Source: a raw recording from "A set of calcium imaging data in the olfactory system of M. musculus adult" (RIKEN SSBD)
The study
Two-photon GCaMP imaging in living adult mice of olfactory sensory neurons (OSNs) and mitral/tufted cell dendrites, during controlled nasal airflow and odor presentation. The series vary airflow rate, odor, dilution, and periodic versus continuous flow.

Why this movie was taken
It is one trial (field posterior2, trial 3) of the airflow-rate series, at rate 200 (probably mL/min). It shows OSN axon terminals in olfactory bulb glomeruli. GCaMP (variant not recorded) brightens when calcium rises. Both panels show the same 509 x 509 µm field, 1.99 µm per pixel. Left: fluorescence in gray. Right: dF/F against the mean of 0-9 s; black no change, red +12%, yellow +32%, white +60% or more, blue -10%, cyan -20%. There are 104 frames, 0.429 s apart, covering 0.0-44.2 s of a 45 s recording. Stimulus times are not recorded; onset near 13 s is only inferred from sampled trials of the series. Frames are a 3-frame running mean, and dF/F is blurred by 4 µm. Motion and bleaching are uncorrected, detector offset is not subtracted, and strong signals can clip. The scan is too slow to resolve sniffs; fast flicker or banding may be aliasing.

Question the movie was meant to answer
Does nasal airflow at this rate change calcium in OSN axon terminals, and if so, in which glomeruli and when?

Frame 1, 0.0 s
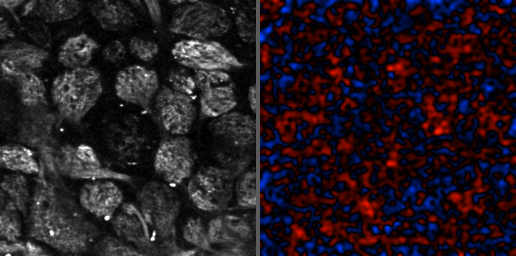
Olfactory sensory neurons in the nose send their axons to the bulb, where axons from cells expressing the same odorant receptor converge into glomeruli and excite mitral and tufted cell dendrites. GCaMP in the axons outlines dozens of these glomeruli as round or oval neuropil territories, most roughly 50-120 µm across. Their mottled texture fits labelled terminals interleaved with unlabelled dendrites and other processes, while the dark surrounds probably hold periglomerular cells and vessels. Streaked fascicles taper into some glomeruli, probably incoming axon bundles. Resting brightness differs between glomeruli, which could reflect indicator level, focal depth or tonic calcium, so it cannot be read as activity alone.

When spikes invade the terminals, calcium enters through voltage-gated channels and triggers glutamate release. Airflow could drive this without added odor: other work shows that many of these neurons respond to mechanical pressure as well as odorants, although traces of odor in the air could also contribute.

The terminals now appear to be at rest. dF/F fluctuates in small patches on both sides of baseline, and the few weakly raised clusters, including one in a central-right glomerulus, barely exceed that noise. They may be spontaneous or breathing-linked activity, but no glomerulus responds clearly as a unit.

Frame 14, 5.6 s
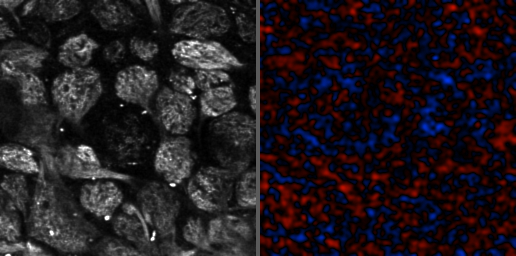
The OSN terminals remain in a resting regime, with no lasting glomerular calcium rise. The central-right glomerulus noted earlier stays weakly raised, at about 3%, through about 1.7 s, longer than the frame averaging alone would explain, then loses that rise by 2.6 s and now sits slightly below baseline. This makes a small spontaneous or breathing-linked fluctuation in its axons more plausible, with calcium then cleared from the terminals, but the change is still close to the noise.

Most of the field shifts together by about 1%: slightly positive near 0.9 s, mostly negative from 2.6 to 3.9 s, then mixed again, with broad bands crossing several glomeruli and the gaps between them. Receptor-specific input should follow glomerular borders, so a weak breathing-linked drive shared by many OSNs, aliased by the slow scan, or slight axial movement could explain these shifts; the tissue does not move sideways with them. The glomeruli keep their resting outlines and texture, so the tissue remains stable enough to serve as a baseline.

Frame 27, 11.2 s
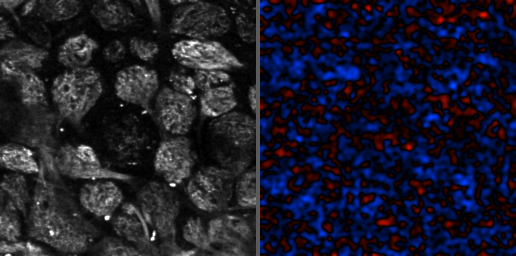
The OSN terminals are still at rest, with no glomerulus showing a lasting calcium rise that fills its borders. Field-wide signal keeps wavering: it leans negative at 7.3 s, is mixed to slightly positive at 8.6-9.4 s, then falls mildly, by about 1%, across much of the field by 11.2 s.

That last dip crosses glomeruli and the spaces between them, so it is unlikely to reflect a pause in particular receptor-defined axons. The tissue does not slide sideways with it, so a slight focus shift or a small fall in breathing-linked firing shared by many OSNs are both possible; steady bleaching alone would not explain the positive swing just before it.

The central-right glomerulus stays partly below baseline through 7.3 s, then becomes mixed, which weakens the idea that its early rise was a distinct axonal event. A weak dip near the edge of the glomerulus below and to its right lasts from about 8.6 s to 11.2 s, but it too is close to the noise. Nothing yet indicates airflow-evoked input.

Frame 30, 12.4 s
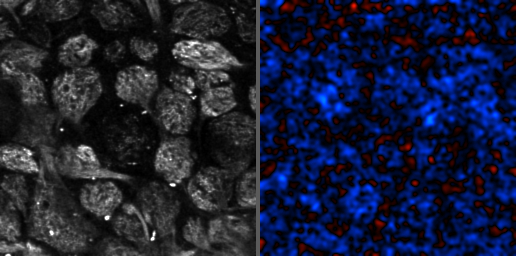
The OSN terminals show no excitatory response yet. Instead, the weak field-wide dip deepens steadily from 11.2 to 12.4 s, longer than the frame averaging alone would explain. It now has glomerular structure: the central-right glomerulus, the large round one in the upper left and a lower one left of centre each average about 5% below baseline, with patches near 10%. The bright left-edge glomerulus dips by less than 2%, and the dim central one by about 1%.

This tempers my earlier view that the dip ignores glomerular borders. A brief lull in breathing-driven or spontaneous OSN firing would let terminals extrude calcium by different amounts in different receptor groups. A small focus shift could also affect glomeruli unequally, and slight negative signal spreads into the gaps between them, but the tissue does not slide sideways and the glomeruli keep their fine texture, so nothing positively supports it. With airflow onset only inferred to follow, this cannot yet be called flow-evoked suppression.

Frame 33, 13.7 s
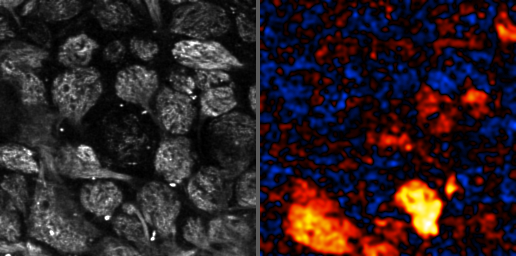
Airflow has probably now begun to drive a selective subset of OSNs, whose spikes let calcium into their axon terminals. At 12.9 s no glomerulus responds. At 13.3 s, two begin to rise: the large lower-left one and the dim one right of the lower midline. By 13.7 s the first averages nearly 20% above rest and the second about 30%, with hotter patches, visibly brightening its neuropil. Frame averaging blurs the exact onset and slope.

The rise largely follows glomerular borders while close neighbours stay near or below baseline, as expected if axons sharing a receptor are recruited together; a focus shift would hardly do this. In other work, airflow drives OSN axons in about half of glomeruli, and mechanosensitivity appears to vary with the odorant receptor (PMC13116878), so pressure could act here, though trace odor remains possible.

Weaker rises, about 5-10%, appear in the central-right glomerulus, its upper-right neighbour, part of the dim central one, and glomeruli at the upper-right corner and bottom edge. The central-right dip has thus reversed, so it was not sustained suppression.

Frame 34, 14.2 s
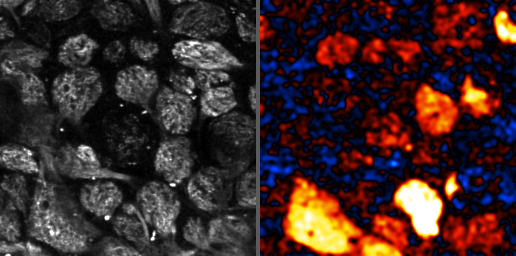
The OSN input is growing stronger and reaching more glomeruli, as spiking loads calcium into terminals faster than they can clear it. The glomerulus right of the lower midline more than doubles its gain within one frame, to about 70% above rest by its fluorescence, while the large lower-left one reaches about 35%, as does the upper-right corner one. The central-right glomerulus has gone from a patchy rise to one that fills its borders at about 17%, suggesting its axons are recruited together. Its upper-right neighbour, near 20%, and glomeruli at the bottom edge also strengthen.

Three glomeruli in the upper row, barely raised before, now show weak rises of about 8%, with the gaps between them near baseline. Their OSNs may be less sensitive or recruited later; frame averaging hides which. The large round upper-left glomerulus and the one below the central-right responder stay near baseline, so the drive remains selective. Probably OSNs carrying different receptors differ in sensitivity to the flow, or to trace odor in it.

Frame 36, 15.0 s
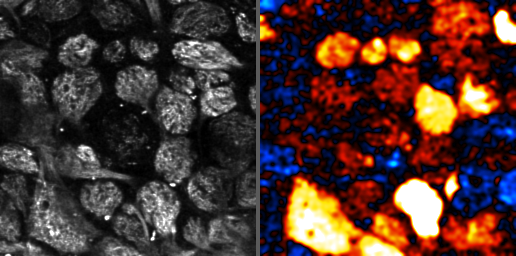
The responding OSNs keep loading calcium into their terminals, and the upper-row glomeruli now climb steeply. These three go from about 8% to 20-30% within 0.8 s, with hotter spots in the two smaller ones. Their axons may reach threshold later, or the same input may build more slowly. The hot spots persist and strengthen, so terminals within a glomerulus probably differ in drive or resting fluorescence.

The glomerulus right of the lower midline has reached about 125% and the upper-right corner one nearly 90%, while the large lower-left one stands near 47% and the central-right one near 38%. Their rise is already slowing. The dim central glomerulus stops growing and becomes patchier, so its axons received weaker or briefer drive.

Meanwhile glomeruli at the right edge and the upper-left corner fall to about 10% below baseline and the left-edge one to about 6%. Reduced tonic firing could lower their calcium, as could presynaptic GABA-B inhibition, which in other work limits calcium entry into OSN terminals and acts both tonically and when driven (PMC8578712). A slight focus shift remains possible, since weak negative signal also appears between glomeruli.

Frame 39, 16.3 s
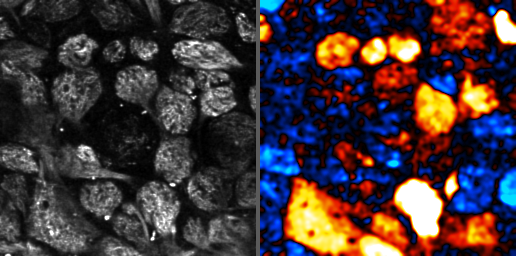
The OSN response is moving from broad recruitment toward contrast: many early-driven terminals pass their peak while slowly recruited ones still load calcium. The large lower-left glomerulus falls from 47% to about 32%, and the central-right one and its upper-right neighbour lose about a fifth, so calcium entry there no longer keeps up with clearance. The glomerulus right of the lower midline peaks near 130% at about 15.4 s and eases to 120%. The two smaller upper-row glomeruli instead climb from 30% to about 45%, so input reaches terminals with different time courses.

The large round upper-left glomerulus, weakly raised by 15.0 s, falls to patchy near-baseline signal by 16.3 s, and most of the dim central one also drops. The right-edge glomerulus reaches nearly 20% below baseline, the left-edge and small one bordering the central-right responder about 12%, and the lower-right one about 5%. Their fairly clear borders favour reduced tonic calcium. Inhibition by active neighbours is less likely, because presynaptic inhibition here is reported to be largely intraglomerular (PMC7335155). But the gaps also darken, so a focus shift, or vessel dilation absorbing light, may contribute.

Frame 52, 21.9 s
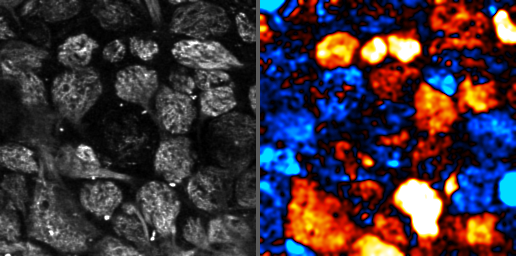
The OSN response is now sustained but uneven: some glomeruli adapt while others build and then hold. The large lower-left glomerulus declines from about 32% to 18%, the central-right one and its upper-right neighbour to about 20%, the upper-right corner one from 85% to 64%, and the glomerulus right of the lower midline from 120% to 90%. The two smaller upper-row glomeruli instead rise to 55-58% by about 19 s and stay there, and the larger one gains slightly, so field-wide bleaching cannot explain the selective decline. If flow continues, calcium-calmodulin desensitization of the cAMP-gated channel, known from odor adaptation (PMC12549891), or presynaptic inhibition could weaken input differently by receptor type.

The left-edge glomerulus deepens to about 22% below baseline by 20.2-20.6 s, then recovers slightly; the right-edge one reaches 27%. The small glomerulus bordering the central-right responder falls to about 20% below, and the large upper-left one turns patchily negative. The edge dips are much deeper and more uniform than the patchy changes in quiet glomeruli, which favours locally reduced terminal calcium. But the tissue also slides by about 0.5 µm and quiet glomeruli change fine texture over this period, so a small focus shift probably adds to the dimming.

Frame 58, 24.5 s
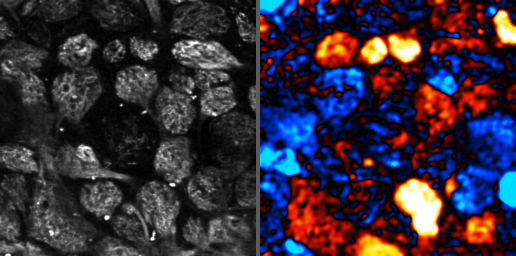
The OSN input is weakening in many driven glomeruli at once, after a plateau. Until about 23.2 s the terminals hold their calcium, so the earlier slow adaptation had nearly levelled off. From 23.6 s the fall begins: by 24.5 s the large lower-left glomerulus, the central-right one and its upper-right neighbour drop from about 20% to 10%, the larger upper-row one from 26% to 17%, and the glomerulus right of the lower midline from about 90% to 60%.

A shared, accelerating fall after a plateau suggests that the airflow drive has stopped or lessened, letting terminals clear calcium faster than it enters. The two smaller upper-row glomeruli lose only about a tenth to a fifth of their gain, so their decay is slower.

The dimmed glomeruli have not yet rebounded: the left-edge one stays near 20% and the right-edge one near 28% below baseline, while the upper-left and lower-right ones darken slightly. Any inhibition may outlast the drive, and the slight tissue displacement also persists, so a focus shift may still contribute.

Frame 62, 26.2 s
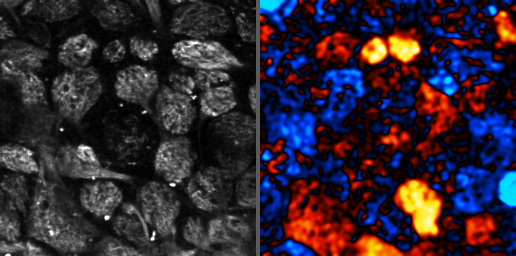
The OSN terminals are clearing calcium after the drive has probably ended, and at least one dimmed glomerulus is recovering. The glomerulus right of the lower midline falls steadily from about 60% to 32%. The upper-right corner and larger upper-row glomeruli also lose more than half of what remained, while the two smaller upper-row ones decline more slowly, to about 35%. Lingering OSN firing, terminal calcium clearance and slow GCaMP unbinding could all shape these tails.

The fall is not uniform: the large lower-left and central-right glomeruli stop dropping at about 7% near 25 s and edge up to 8-9%. Some residual or breathing-linked input may persist there. The dim central glomerulus also regains a weak patchy rise.

The left-edge glomerulus rises from about 20% below baseline to patchy near-baseline signal within 1.7 s. Permanent bleaching cannot explain that; release from presynaptic inhibition or resumed tonic firing could, as could a reversing focus shift, though the tissue has hardly moved back yet. The right-edge glomerulus remains about 25% dim, so recovery is selective.

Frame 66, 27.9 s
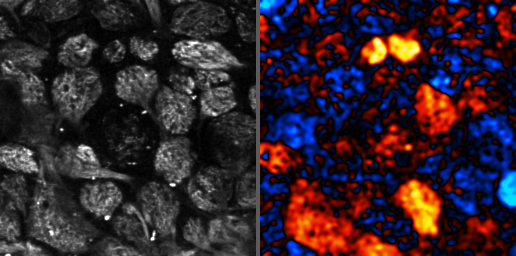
The OSN terminals are splitting into two behaviours after the probable end of flow: some keep clearing calcium while others gain it again. The left-edge glomerulus, the clearest case, climbs from just below baseline to about 8% above it, over more than half its territory. The large lower-left and central-right ones rise more modestly, to about 12-13%, again across their borders, and the dim central one reaches about 5%.

Meanwhile the upper-right corner and larger upper-row glomeruli fade toward patchy baseline, the one right of the lower midline slips to about 22%, and the two small upper-row ones decline slowly. Such opposite, border-matched changes are hard to explain by bleaching or a uniform focus shift.

The left-edge terminals have overshot, so lifting presynaptic inhibition alone would not suffice unless their drive is now above baseline. Rebound firing of suppressed OSNs, or renewed breathing-driven input, is plausible. The right-edge glomerulus is recovering too but more slowly, from about 25% to just under 20% below baseline, so release from suppression has its own pace in each glomerulus.

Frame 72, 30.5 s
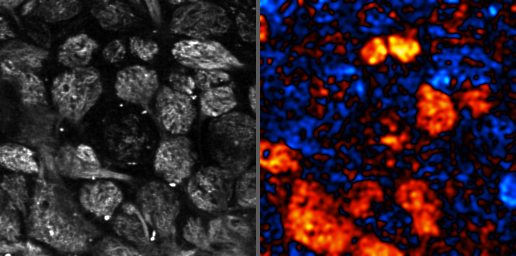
The OSN terminals are sorting into a new post-flow pattern: the evoked calcium keeps draining while a weaker, slower activity spreads. The glomerulus right of the lower midline falls steadily from about 22% to 11%, and the two small upper-row ones decline to 22% and 28%, so their axons probably receive lingering drive, since GCaMP kinetics alone should not differ this much between glomeruli.

Meanwhile the left-edge glomerulus keeps climbing to about 13%, and the large lower-left and central-right ones edge up to about 14%. The central-right one's upper-right neighbour, after slipping to about 4%, fills in to about 9%, and the round glomerulus left of the lower midline goes from about 3% to 6%. This gradual, roughly simultaneous and border-matched gain suggests raised tonic or breathing-driven firing, perhaps with presynaptic inhibition lifting.

The right-edge glomerulus eases from just under 20% to about 10% below baseline, and the lower-right one returns near baseline, though the tissue is also sliding partly back and could contribute to both.

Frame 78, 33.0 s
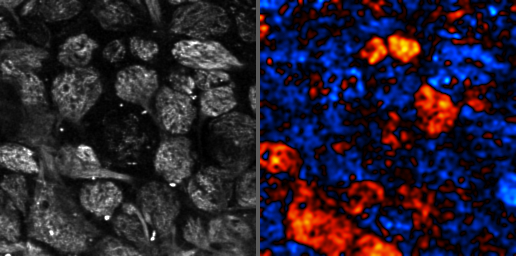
The late, slow OSN activity has stopped spreading and is shrinking to fewer glomeruli. The central-right glomerulus's upper-right neighbour fills most fully near 30.9 s, at about 10%, then falls to patchy signal near 4% by 33.0 s, so its gain was transient. The round glomerulus left of the lower midline keeps its rise of about 7% to 32.6 s, then also becomes patchier. The left-edge, central-right and large lower-left glomeruli ease from about 13-16% to 9-11%, so tonic or breathing-driven input probably persists most in these axons.

The evoked calcium is nearly cleared from the glomerulus right of the lower midline, now a patchy 4%. The two small upper-row glomeruli decline to about 15% in the left and 22% in the right, consistent with lingering drive.

By 33.0 s much of the field leans below baseline, including gaps and the bright streaked upper-right glomerulus, which falls to about 6% below. That points to focus drift, breathing movement or bleaching, which may exaggerate the declines. The right-edge glomerulus has stopped recovering, at about 10% below baseline since 30.5 s.

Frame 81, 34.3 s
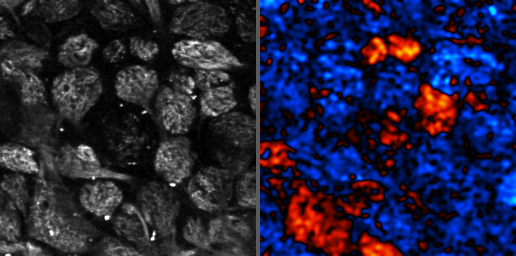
The OSN terminals are giving up most of their remaining calcium gain, and the strongest early responder has now returned to rest. The glomerulus right of the lower midline falls from about 4% to just below baseline, about 10 s after the probable end of flow. So long a tail suggests that its axons kept firing for a while, beyond what GCaMP decay alone would explain.

The left-edge glomerulus loses its even fill, dropping from about 9% to 4%, and the one left of the lower midline keeps only a partial rim, while the large lower-left and small upper-row ones also ease, the right small one to about 16%. Part of this is probably shared drift or movement, since negative signal also deepens in silent glomeruli and gaps. Against that trend, the central-right glomerulus holds near 10%, so its tonic or breathing-driven input probably persists; a patch in the dim central one also lasts.

The right-edge glomerulus stays about 11% below baseline, so its recovery remains stalled.

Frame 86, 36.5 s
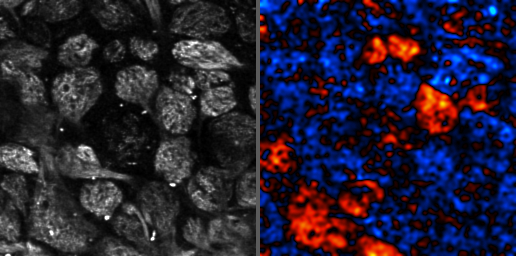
Most OSN terminals change little, with at most a slight regain of calcium in a few receptor groups long after the evoked response faded. The central-right glomerulus stays at about 10-11%, its upper-right neighbour refills from about 1% to 5%, and the one left of the lower midline goes from about 2% to 5%, recovering part of its territory. Resumed tonic or breathing-driven firing could reload these terminals; aliased breathing could produce such slow waxing and waning.

The field also lifts by about 1% toward baseline, including silent glomeruli, so focus or movement probably supplies much of these small gains. It does not affect every glomerulus: the one below the central-right one stays about 5% below baseline. The large lower-left glomerulus holds at 7-8%, and the two small upper-row glomeruli keep losing calcium slowly, to about 11% and 14%, so their long tail continues.

The right-edge glomerulus moves from about 11% to 5% below baseline, so its recovery had only paused, though the shared lift may contribute. The early responder right of the lower midline stays near rest.

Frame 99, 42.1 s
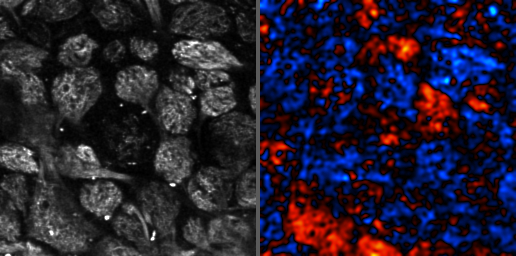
The slight late OSN gains fade again, and most of these terminals drift back toward rest at their own pace. The central-right glomerulus peaks near 13% at 37.3 s, then thins to a patchy 7% by 42.1 s. The one left of the lower midline loses its fill first, by 37.3 s, and the left-edge one fades slowly from about 6% to 1%.

The clearest separate event is in the right small upper-row glomerulus, which climbs from about 11% at 38.2 s to 16% near 40.3 s and then returns to 11%, while its left partner hovers at 6-7% and ends near 4%. Since a field-wide shift would not separate these neighbours, that receptor-specific group of axons probably fluctuates in its own tonic or breathing-driven input, although aliasing hides the true rhythm. The large lower-left glomerulus becomes patchy, near 5% at 39.5 s, and refills only to about 7%, close to the noise.

The right-edge glomerulus dips slightly again to about 8% below baseline by 38 s and eases to 6%, a change small enough for focus or movement to explain.

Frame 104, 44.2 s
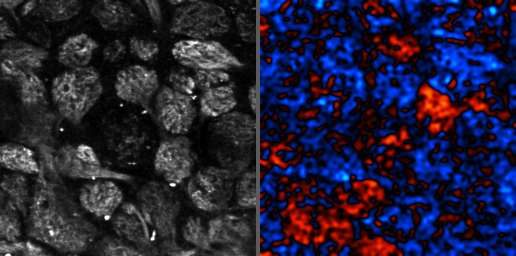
The OSN terminals end the recording with small, unsynchronised calcium changes rather than a uniform return to rest. The right small upper-row glomerulus falls from about 11% to 6%, and its left partner is nearly back to baseline. The long tail in these axons is therefore finally ending, about 20 s after flow probably stopped. The large lower-left glomerulus also slips, to a patchy 4%.

Meanwhile the central-right one edges from about 7% to 9%, and the one left of the lower midline refills from its upper rim to about 4%. These opposite trends may reflect separate tonic or breathing-driven inputs, but they are close to the resting noise, and that rim abuts a dimming axon bundle, so slight tissue displacement may contribute.

Over the whole trial, a selective set of OSN axons responded from about 13.3 s, most weakening from about 23.6 s. That timing fits airflow-evoked input, although this one trial cannot separate pressure from trace odor, or the late fluctuations from aliased breathing.

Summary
OSNs expressing one odorant receptor send their axons to shared glomeruli. Spikes there admit calcium, trigger transmitter release and brighten GCaMP. Until 12.9 s the terminals showed only weak fluctuations, including a shared dip of about 2%, reaching 5% in some glomeruli, at 11.2-12.4 s. From 13.3 s, selected glomeruli loaded calcium within their borders: first the large lower-left one and the one right of the lower midline, then the central-right one by 14.2 s. Three upper-row glomeruli climbed steeply by 15.0 s. Peaks ranged from about 30% to 130% above rest. Others, notably at the left and right edges, fell to about 22-28% below baseline, perhaps through reduced tonic firing or presynaptic inhibition.

Early responders peaked at about 15-16 s, and most adapted until 23 s; the strongest eased from 130% to 90%. The two small upper-row glomeruli built to 55-58% by about 19 s and held. From 23.6 s many fell together, so the drive probably ended or weakened. Clearance was uneven: the glomerulus right of the lower midline neared rest by 34 s, but the right small upper-row one still held about 16% then and 11% at 42 s. The left-edge glomerulus overshot baseline, by 8% at 27.9 s and 13% at 30.5 s. Weak fluctuations, most near the noise, lasted until the end.

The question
Partly answered. Terminal calcium changed in a selective set of glomeruli, rising from 13.3 s and mostly weakening from 23.6 s. The 13.7 s frame shows the first responders beside unresponsive neighbours. The 24.5 s frame shows the upper-row, upper-right corner and bottom-edge glomeruli still raised, with others dimmed. The 33.0 and 44.2 s frames show incomplete return to rest. Border-matched rises make movement an unlikely cause. The dips are less certain: the tissue slid by about 0.5 µm and changed fine texture while they deepened, although the edge dips were far larger and more uniform than changes in quiet glomeruli. Airflow is reported to drive OSN axons in about half of glomeruli (PMC13116878), which fits this selectivity. The link to airflow here rests on an inferred onset, and one trial without a no-flow control or other rates cannot separate pressure from trace odor or show dependence on this rate.

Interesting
1. The left-edge glomerulus dims to about 22% below baseline, then rises to 8% above it by 27.9 s and 13% by 30.5 s. This could be release from suppression followed by rebound or renewed OSN firing. The right-edge one dims more and only partly recovers. Moderately sure of the reversal, unsure of the cause. Test: repeat trials with a calcium-insensitive reference dye and block GABA-B receptors, although their inhibition is reported to be largely intraglomerular (PMC7335155).

2. Time course differs between glomeruli: most early responders peak within about 2 s and adapt, while the small upper-row ones reach half their peak about 1 s later, do not adapt, and one outlasts the probable flow by nearly 20 s. Receptor types may differ in sensitivity or in odor retention. Fairly sure of the differences. Test: faster imaging, humidified filtered air, graded flow and identified receptors.

3. Several strong responders look dim at rest, while the suppressed left-edge glomerulus looks bright. High tonic calcium might leave little room for increase and more for decrease. Low confidence: indicator level and baseline fluorescence also affect dF/F, and some bright glomeruli barely change. Test: lifetime or ratiometric calcium imaging, with naris occlusion to lower tonic input.

